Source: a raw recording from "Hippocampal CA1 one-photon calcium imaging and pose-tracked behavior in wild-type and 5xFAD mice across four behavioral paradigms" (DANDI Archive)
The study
The authors imaged dorsal CA1 in freely moving mice through a GRIN lens with a head-mounted miniscope, in open fields and a contextual fear task. The collection is for asking how CA1 cells represent place, movement, objects and context across days, genotypes and treatments (saline or the NMDA-receptor blocker MK-801).

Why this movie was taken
It is one routine recording of many, not chosen for its content. Mouse F06 (5xFAD Alzheimer's model, male, 12 months) explores a round 98 cm arena on day 3 of 3, one day after MK-801 (0.3 mg/kg); no injection today. GCaMP6s brightens as calcium rises in active neurons. Left: fluorescence, fixed contrast. Right: local dF/F above each pixel's 30th percentile, diffuse background removed, black 0 to white +84.4%; field-wide changes show only on the left. The clip lasts 59.43 s from 514 s into the session; 178 frames, each averaging 10 (about 0.34 s); 2.42 µm per pixel. Lossy compression leaves blocky texture. Rearing (auto-scored): 8.9-10.3, 21.9-28.0, 50.7-52.0, 57.6-59.4 s. Fastest 2 s bins start at 2, 6, 10, 14, 28 and 42 s. By the wall from 43.2 s.

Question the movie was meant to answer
Where and when does calcium change across the CA1 field, and does it relate to locomotion, rearing or arena position?

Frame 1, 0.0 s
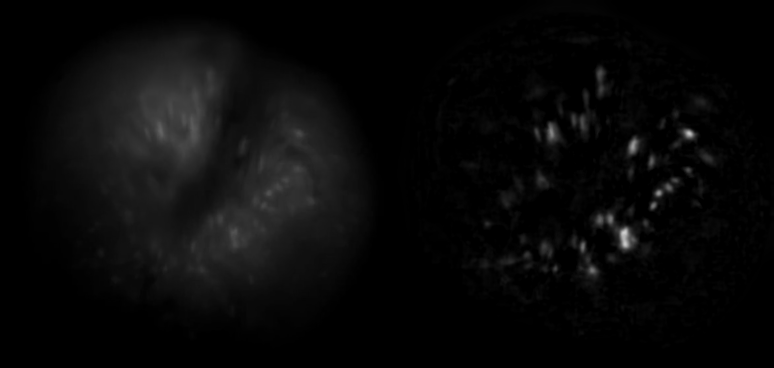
Pyramidal neurons of dorsal CA1 combine input from CA3 and entorhinal cortex, held in check by local interneurons. In healthy mice many act as place cells, firing when the animal crosses particular spots, with neighbours often preferring unrelated places. Spikes open voltage-gated calcium channels, and GCaMP6s reports the calcium entry, typically fading over a second or more, so a bright cell may have fired moments earlier. Here the animal carries 5xFAD amyloid pathology, which in other studies makes hippocampal firing less selective, and had NMDA receptors blocked a day ago. The recording asks whether activity follows running, rearing or position.

At the outset, a scattered minority of cells holds calcium above its own low level: a few dozen compact, soma-sized spots, strongest in a cluster that probably merges several neighbours. Active cells lie on both sides of a dark band, probably a large vessel absorbing light. Beyond it, a row of round spots about 30 µm apart fits adjacent somata; the elongated profiles on the opposite side may be obliquely viewed cells or optical stretching. No rearing is scored yet and the first fast bin starts at 2 s, so this activity precedes both. One frame cannot tell rising from decaying calcium.

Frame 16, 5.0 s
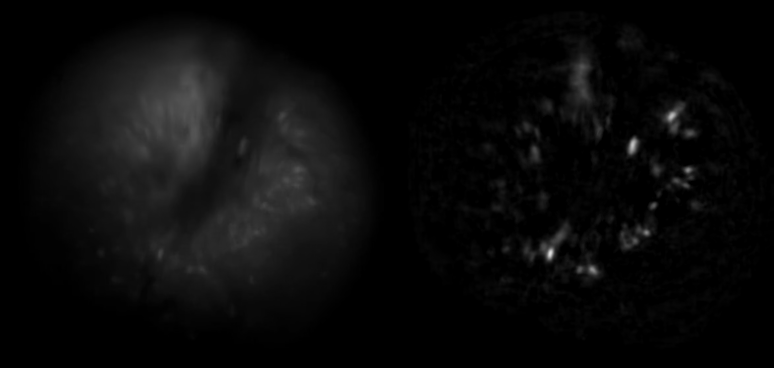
CA1 activity passes from one small set of neurons to another over these five seconds, while raw fluorescence across the field climbs by roughly a tenth, partly before and partly during the fast bin at 2 s. A rise shared by every region is probably summed neuropil and out-of-focus firing, though brain movement is possible. The strong cluster fades and breaks into several smaller spots, supporting the idea that it held several neighbours. In the row of somata, calcium peaks in a cell at the near end by about 1.7 s and then wanes, while cells at the far end strengthen from about 3.4 s. A neuron beside the dark band brightens by 1.7 s and stays high past 4 s, longer than one brief burst would likely last, so it probably kept firing.

By 5 s new signals appear at both ends of this side, one with a 60-80 µm tail that could be a dendrite or overlapping cells. A diffuse patch across the band is probably out-of-focus cells or neuropil, though tissue shift is possible.

Some single-cell rises precede the fast bin, so running did not start them. Such turnover would suit place cells; the mouse enters the centre zone at 2.3 s, but its finer position is not given.

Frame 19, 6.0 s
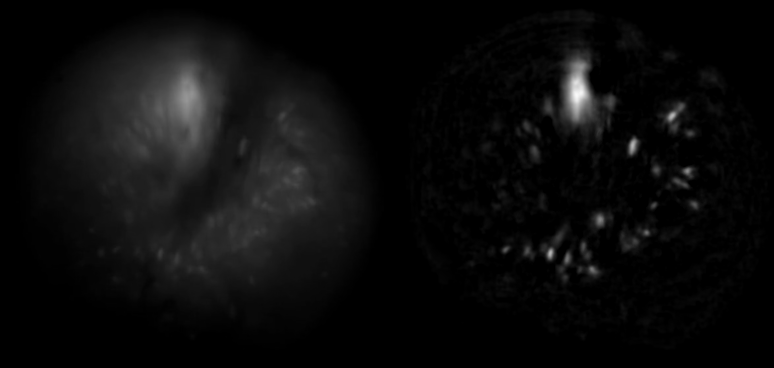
A large local calcium rise now dominates the CA1 field. The faint patch across the dark band at 5.0 s climbs steadily to its strongest level by 6.0 s, in raw fluorescence as well as dF/F. It is smooth-edged and spans roughly 80 by 190 µm, far more than one soma, so it probably reflects several cells and their dendrites firing together, or strongly active tissue out of focus; astrocyte calcium is possible if those cells express the indicator. It grows in place while nearby cells hold position, making the tissue shift suggested earlier less likely. Hyperactive clusters are reported near amyloid plaques in other models, but nothing here shows plaques.

Elsewhere turnover continues: a neuron across the band starts up from about 5.4 s, several small cells brighten at the lower end, and the tailed signal there fades. The persistent cell beside the band remains high. The patch's rise begins before the fast bin at 6 s and well before rearing, so neither triggered it.

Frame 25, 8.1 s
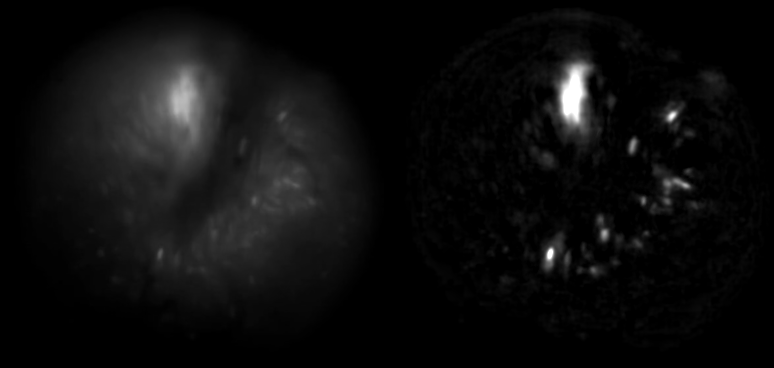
The large calcium rise across the dark band is still building, so its level at 6.0 s was not the peak. Its core begins to exceed the dF/F display limit at about 6.4 s, and raw fluorescence also brightens. A climb of more than two seconds suits sustained firing or progressive recruitment of overlapping cells better than one brief burst, though slower astrocyte calcium remains possible. The rise stays in place rather than spreading as a wave.

Among the small cells, activity narrows. One neuron at the lower end strengthens until about 7.4 s and stays high while most of its neighbours fade, as expected if nearby cells receive different input. Farther along, one cell dims while another about 40 µm away brightens. The long-active cell beside the band begins to wane, and new diffuse signals appear near the row of somata by 7.7-8.1 s.

This interval largely covers the fast bin at 6-8 s. Raw fluorescence rises by about 5-13% even in regions far from the patch, so a diffuse gain accompanies running; light scattered from the patch may add to it. Single cells rise and fall together within the bin, so running alone does not set who fires. Rearing has not begun.

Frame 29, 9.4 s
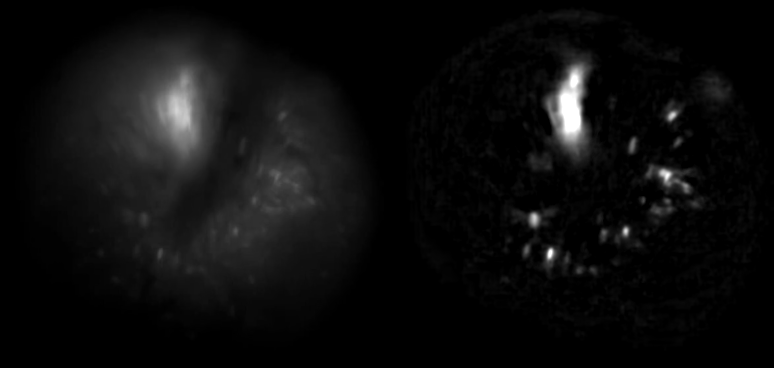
CA1's large calcium event is now changing shape, as if its active members are turning over. Signal weakens at its upper end while the strongest part extends about 30 µm toward the lower end, and a separate narrow strand strengthens along its outer flank from 8.7 s. This modifies the earlier view that the rise simply stayed in place. Nearby small cells hold position, so staggered activity in overlapping cells or processes is likelier than tissue shift; slow astrocyte calcium remains possible.

A neuron on the same side, near the lower end of the band, climbs from a trace at 8.4 s to a strong signal by 9.4 s. Across the band, one soma rises at 9.1-9.4 s as another about 60 µm away fades. In the row of somata, the near end gains calcium mostly by 8.7 s.

Rearing starts at 8.9 s, but most of these rises begin earlier. Only the late soma appears after onset, and one coincidence cannot establish a link.

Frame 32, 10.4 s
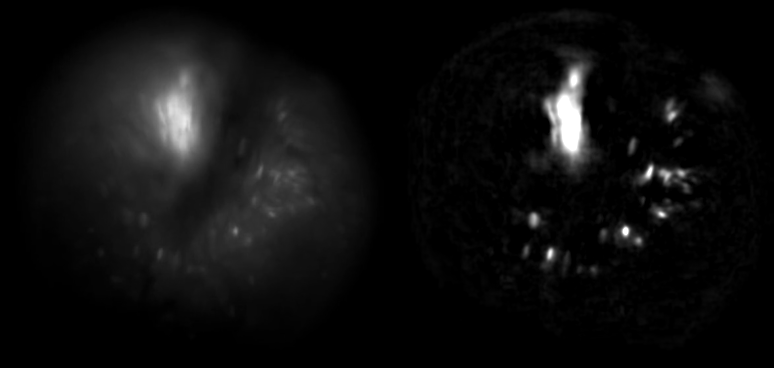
CA1's large calcium event keeps recruiting toward its lower end. Its strongest part advances another 40-50 µm in a second, and narrow strands along the outer flank strengthen. That is far slower than spikes travel along axons, so it fits staggered recruitment of overlapping cells or processes, or slow astrocyte calcium. Part of the advance may just be dim tissue growing bright enough to exceed the display limit.

Across the band, activity shifts between close neighbours. An elongated cell climbs from a trace at 9.4 s to a strong signal by 10.4 s while the bright centre of the adjoining cluster fades. Farther down, a compact signal emerges from a diffuse patch, and the soma that began rising at 9.1 s strengthens until about 10.1 s, when a neighbour some 40 µm away joins it.

Most of these gains begin during the rear (8.9-10.3 s) and before the fast bin at 10 s, so running did not start them. Other cells fall during the same rear, so it has no uniform effect.

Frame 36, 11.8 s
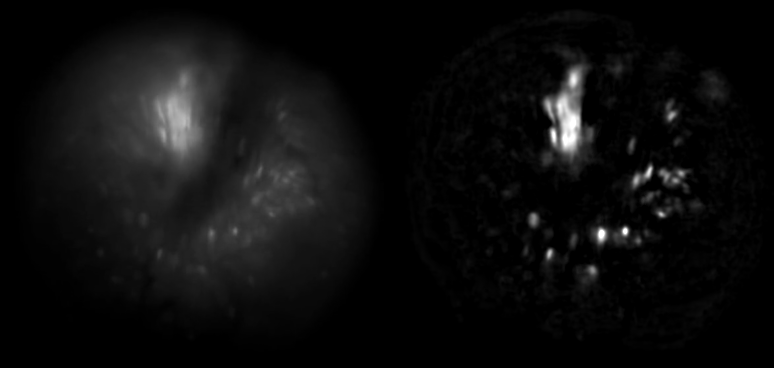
CA1's large calcium event peaks near 10.4 s, stops advancing and starts to decay, about six seconds after it began. Its core falls back below the display limit from about 11.1 s, in raw fluorescence too, and separates into parallel narrow strands. That supports several overlapping elongated cells or dendrites over one uniformly active mass, although astrocyte calcium remains possible. Decline is not uniform: a short strand on the lower outer flank strengthens to about 11.1 s and holds, and a faint patch appears on the flank facing the band, so some members still gain calcium as others lose it.

Across the band, a soma climbs from a trace at 10.4 s to a strong signal by 11.1 s and stays high, about 60 µm from a soma already active, probably through a burst of spikes. A second elongated cell brightens beside the first by 11.8 s, and a diffuse signal builds near the lower end as somata across the band fade.

All this falls within the fast bin at 10-12 s. While single cells both gain and lose calcium, raw fluorescence across the rest of the field rises by about 5-17% to a peak near 11.5 s. Running thus accompanies a diffuse gain, probably neuropil and out-of-focus cells, but does not set who fires.

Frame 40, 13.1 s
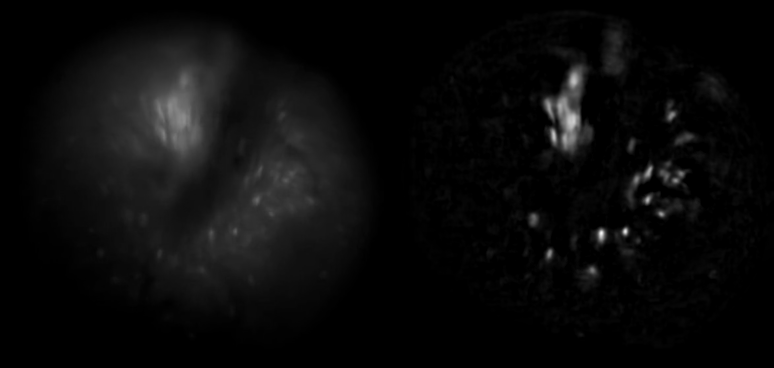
CA1's large calcium event is now in smooth decline, while a few other cells take up activity. Its core dims in every frame, in raw fluorescence too, and the parallel strands separate further. A fade lasting two seconds or more fits slow GCaMP6s decay with some lingering spikes, though astrocyte calcium is not excluded. The faint patch facing the band holds as the core falls, so it probably belongs to different cells.

Across the band, one soma in the cluster strengthens from 11.8 to 12.4 s and then holds, while the two strong somata nearer the lower end wane. A diffuse crescent about 60 µm long builds by 12.4-12.8 s, and a curved streak joins the elongated pair at 13.1 s; both could be processes or out-of-focus cells. A broad patch grows over the band's upper end, where changing absorption by blood could mimic calcium.

The fast bin ended at 12 s, and raw fluorescence across the field then falls by a tenth or more, as if the diffuse activity that rose with running ebbs. Single cells still gain and lose calcium, so their turnover does not require fast running.

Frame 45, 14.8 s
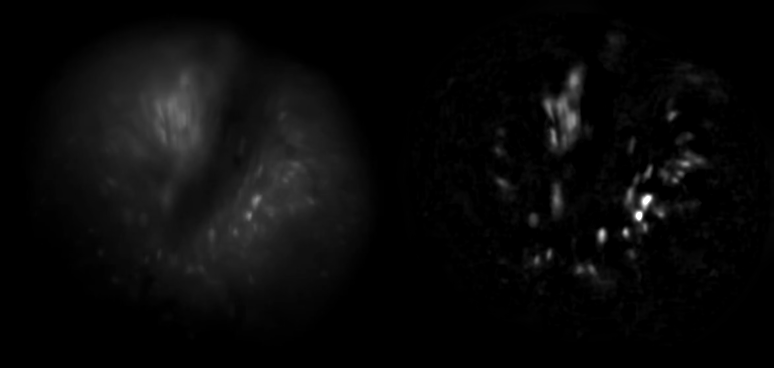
Two CA1 neurons about 40 µm apart now fire strongly in sequence beside the fading cluster across the band. The lower climbs from a trace at 13.4 s to beyond the display limit by about 14.1 s. The upper, active earlier and dimming until 13.8 s, rises again and catches up by 14.4 s; both also brighten in raw fluorescence. Rises this fast fit bursts of spikes, unlike the slow build-up of the large event. Shared input or overlapping place preferences could explain the pairing, but one episode cannot show either.

The large event keeps decaying, and its band-facing patch now fades too. Toward the lower end on its side, an elongated signal about 70 µm long grows from 14.1 s, probably a process or out-of-focus cells, and fainter patches appear farther out. The patch over the band's upper end wanes.

The lower neuron starts before the fast bin at 14 s; the later gains coincide with it, so running may contribute but did not start the sequence.

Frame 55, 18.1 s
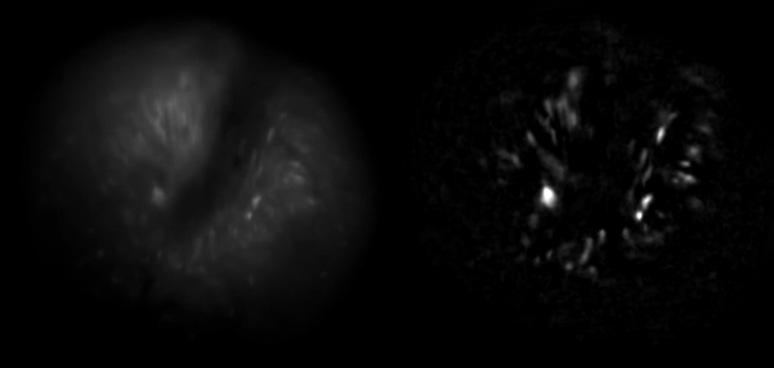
CA1's single-cell activity holds almost steady until about 15.8 s, then passes to a different set of cells. Meanwhile raw fluorescence across the field rises by about 5-15%, peaking near 16.3 s at the end of the fast bin, which again suggests a diffuse gain with running.

Beside the band, on the large event's side, a new signal is faint and diffuse at 16.5 s and climbs to beyond the display limit by 18.1 s, in raw fluorescence too. At roughly 35 by 50 µm it exceeds one soma, so it is probably a blurred, strongly firing neuron or a few overlapping ones. It lies about 25 µm from the fading elongated signal, so they are probably different sources.

Across the band, an elongated cell near the upper end rises by 17.1 s and peaks near 17.5-17.8 s. The bright pair wanes from about 16.5 s, the upper cell more than the lower, and a soma farther down also fades. Faint strands appear at several sites; a slight focus change could contribute, though the pair holds position.

The fast bin ended at 16 s and no rear is scored until 21.9 s, so the single-cell gains need neither fast running nor rearing.

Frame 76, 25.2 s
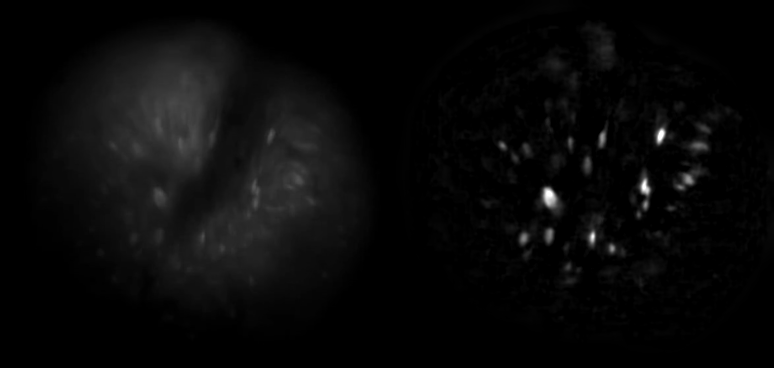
CA1 hands activity to a new set of neurons, in stages that straddle the start of the long rear at 21.9 s. Across the band, the bright pair fades while an elongated signal appears about 80 µm farther up by 19.5 s and strengthens. Between 21.5 and 22.8 s it exceeds the display limit, its brightest point now about 25 µm lower; nearby cells stay put, so a second, overlapping neuron probably joined. The cell near the band's upper end also regains calcium by 20.5 s and stays high, probably through repeated firing.

The strong source beside the band dims until 21.5 s, then recovers by 22.8 s, which suggests renewed spiking. Two compact somata also appear by then. By 24.2 s another neuron lights up with a thin process about 70 µm long, probably a dendrite, and a soma near the lower end follows at 25.2 s.

Several gains thus cluster around rear onset, but others precede it and none requires fast running. The mouse stays in the centre zone and averages only about 1 cm/s from 20 s, so a change of place is an unlikely cause of the handover, but one rear cannot establish a link to rearing.

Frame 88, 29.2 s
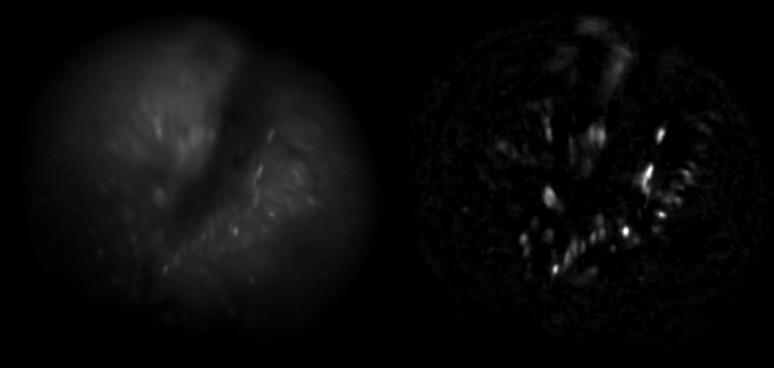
A chain of neighbouring CA1 neurons now gains calcium almost together, and then the whole field brightens. A cell near the lower end of the band brightens by 27.2 s, and by 27.9 s a series of weaker spots about 30 µm apart fills in between it and a soma farther along that exceeds the display limit. The strong cells probably fire bursts on shared excitation or brief disinhibition. A small focus change could help reveal the weaker spots, but other cells hold position and dim meanwhile.

Across the band, the elongated source fades by 26.5 s, then calcium returns about 40 µm farther up by 27.9 s, supporting two overlapping neurons active in turn. The large source beside the band slowly decays.

The chain appears before the rear ends at 28.0 s and before the fast bin, so running did not start it, though landing could contribute. Raw fluorescence then rises by about 13-35% across the field, peaking at 29.2-29.5 s, as the mouse runs out of the centre zone. That shared gain probably reflects neuropil and out-of-focus cells recruited with running, though brain movement could add to it. A broad patch on the large event's side also appears at 29.2 s.

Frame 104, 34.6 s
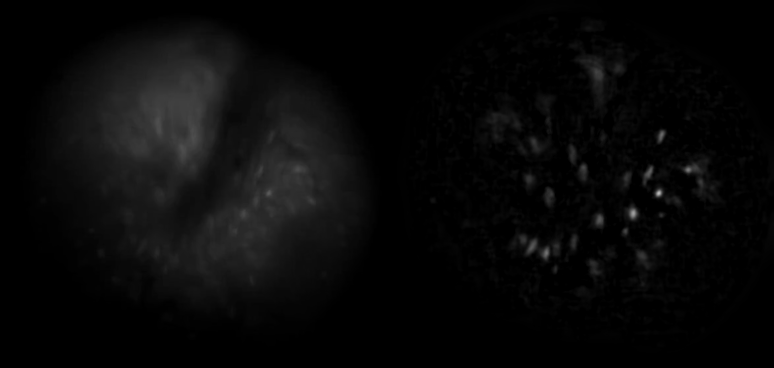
CA1's activity passes briefly to two small groups of cells, then ebbs. On the large event's side, two sources about 35 µm apart appear beside the band by 29.9 s and peak near 30.9 s; a cluster near the lower end rises and peaks alongside them. A quick shared rise and decline over several seconds suits near-synchronous bursts followed by slow GCaMP6s decay, perhaps with lingering spikes.

The weak spots in the chain have largely gone by 30.2 s, fast for this indicator, so a focus shift probably contributed to them. Field-wide raw fluorescence also subsides after the run.

Across the band, turnover is slower: one soma appears by 30.9 s and strengthens to 32.9 s, a second peaks around 32.9-33.6 s, and a third, about 80 µm away, grows to 34.6 s as the second wanes.

The paired rise begins in the last half-second of the fast bin, which ends at 30 s, so running may contribute, but the later handovers require neither fast running nor rearing.

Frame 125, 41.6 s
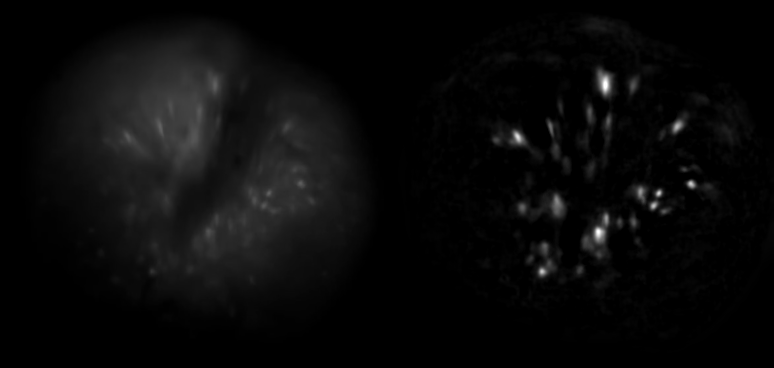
CA1 activity first settles on a few persistent cells, then spreads abruptly to many sites. Across the band, one soma strengthens by 35.6 s and a second joins by 36.9 s; both stay high past 40 s. A compact soma near the lower end does the same from 38.3 s. Plateaus this long suggest repeated spiking.

On the large event's side, two neighbouring sources peak near 38.3-39.3 s. A source at the band's upper end then climbs from 39.3 s to beyond the display limit by 40.3 s, brightening in raw fluorescence too. A strand nearly 200 µm long, extending from it along the band, could be a dendrite, overlapping cells or changing absorption at the vessel edge.

Between 40.3 and 41.6 s, many cells and thin strands brighten on both sides. This fits a brief population burst, but the raw strands and band edge also sharpen, so a focus shift probably contributes; persistent somata hold position, arguing against sideways movement. The change precedes the fast bin at 42 s and wall contact, with no rearing scored, though movement could have started just before that bin.

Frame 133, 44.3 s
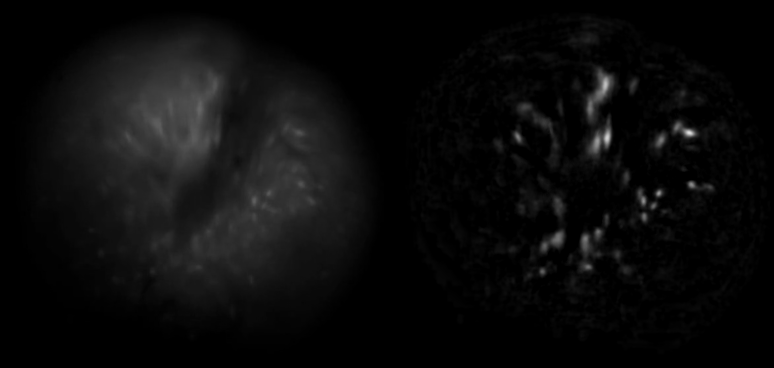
CA1's diffuse signal makes its largest shared rise of the recording so far during the fastest run (42-44 s, 25 cm/s). Raw fluorescence climbs by about 13-37% in every region checked, starting by 41.6 s and peaking mostly near 43.3 s. This probably sums neuropil and many out-of-focus cells; a lag under a second suits neurons better than astrocytes, whose locomotion response lagged by several seconds in mouse cortex (PMC10278990). Brain movement or blood changes could add to it.

Against that background the sharp signals break up. Many cells that lit up by 41.6 s dim from about 42.0-42.6 s, as expected of GCaMP6s decay after a brief burst, though a focus change and removal of the rising background could exaggerate the fall. Three somata in the cluster across the band hold position, so the tissue has not slid sideways.

Along the band's edge, on the large event's side, two elongated sources about 30 µm apart climb from faint strands at 43.0 s to strong signals by 44.0 s, probably adjacent cells or dendrites, while the upper-end source extends into a curved strand. Across the band, a compact cell rises from a trace at 42.6 s to a strong signal by 44.0 s.

The mouse reaches the wall at 43.2 s, after most of the diffuse rise, so running explains its timing better than wall contact. For the single cells neither can be singled out.

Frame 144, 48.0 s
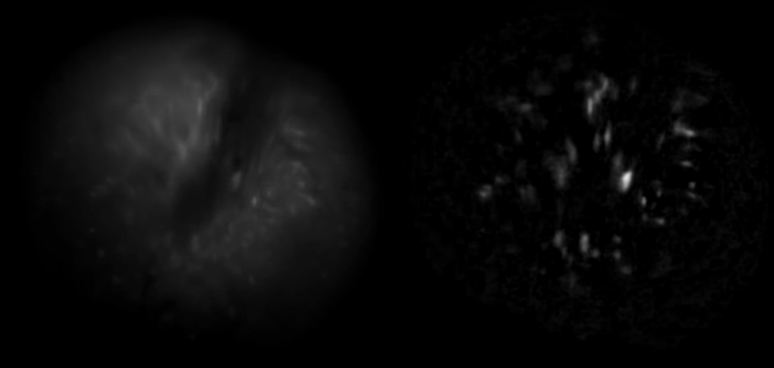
CA1's earlier activation keeps ebbing, and then one neuron takes over. The paired sources and upper-end strand along the band fade gradually in place, as expected if GCaMP6s signal decays while spiking slows. Across the band, several short, stacked signals appear together by 45.0 s and persist weakly; these could be coactive cells, though a slight focus change may help reveal them.

On that side, at the band's margin, a compact source climbs from a trace at 46.3 s to about the display limit by 47.3 s and stays high at 48.0 s, brightening in raw fluorescence too. Such a fast, local rise probably reflects a burst of spikes in one neuron.

On the large event's side, a diffuse patch about 100 µm wide appears by 47.3 s, then dims and reshapes by 48.0 s. This is briefer than the large event, so dendrites, neuropil or out-of-focus cells are plausible.

Both late rises come over two seconds after fast running ended and before the next rear. The mouse is already by the wall, so a place preference is possible but untested.

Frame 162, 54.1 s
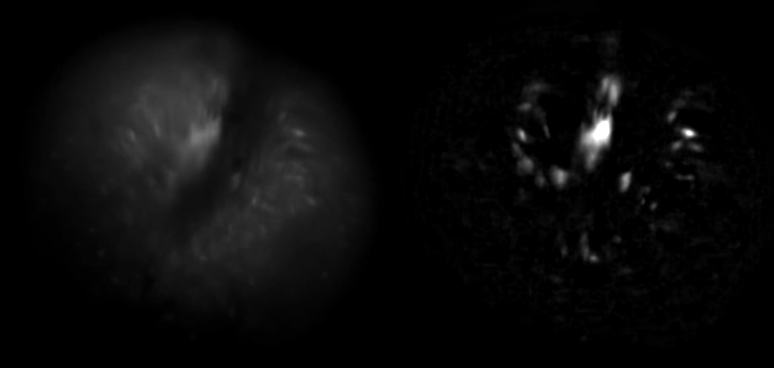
CA1 produces another large, local calcium surge, this time abruptly. Beside the band, on the earlier large event's side, elongated sources strengthen from 50.4-51.0 s, and a faint haze joins them by 53.1 s. Within the next second, a core roughly 30 by 50 µm exceeds the display limit, with a weaker tail below it, and raw fluorescence brightens too. This probably reflects near-synchronous firing of overlapping cells and dendrites; the speed favours spikes over slow astrocyte calcium. The raw texture changes there too, so local tissue movement may contribute, though cells across the band hold position.

Across the band, an upper-end cell is strong by 50.0 s and stays bright, suggesting repeated spiking. The margin neuron fades until 51.4 s, recovers by 52.0 s, then wanes again, which fits a second burst.

The upper-end gain precedes the rear (50.7-52.0 s). The strands and the margin neuron's recovery overlap it, but the surge comes over a second after it ends, without fast running. The mouse stays by the wall throughout, so wall contact alone does not time these events.

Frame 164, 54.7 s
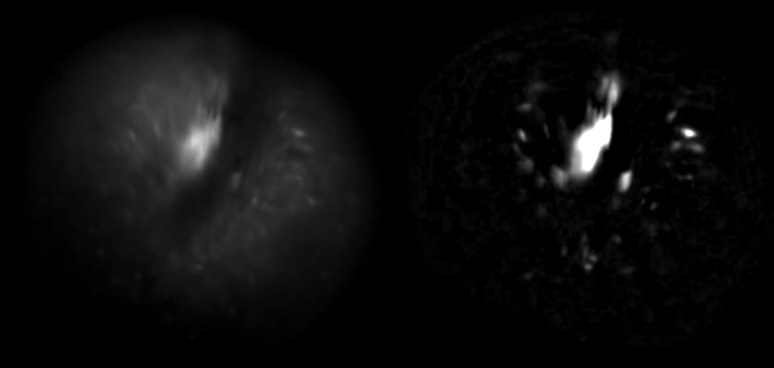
CA1's local surge keeps growing, and its active zone extends toward the lower end within about two thirds of a second. The region beyond the display limit lengthens from about 50 to 130 µm, mostly in the first third of a second; raw fluorescence brightens there too. Its edge facing the band stays put. The lower tail was already active, so part of the advance is dim tissue crossing the display limit. Still, growth of roughly 100 µm per second fits near-synchronous spiking in overlapping cells and dendrites better than an astrocyte wave, typically tens of µm per second. It also outpaces the first large event, and the aberrant waves of 5-25 µm per second seen in CA1 after viral indicator expression (PMC11265795), although those too were confined and plateau-like. Reduced inhibition, reported in 5xFAD CA1 slices (PMC8204558), could contribute but is not tested here.

Across the band, the margin neuron regains some calcium, while small cells on the surge's outer flank dim. Focus change or background removal may exaggerate that dimming.

No rear or fast run coincides, so the surge probably reflects local or incoming drive unrelated to either.

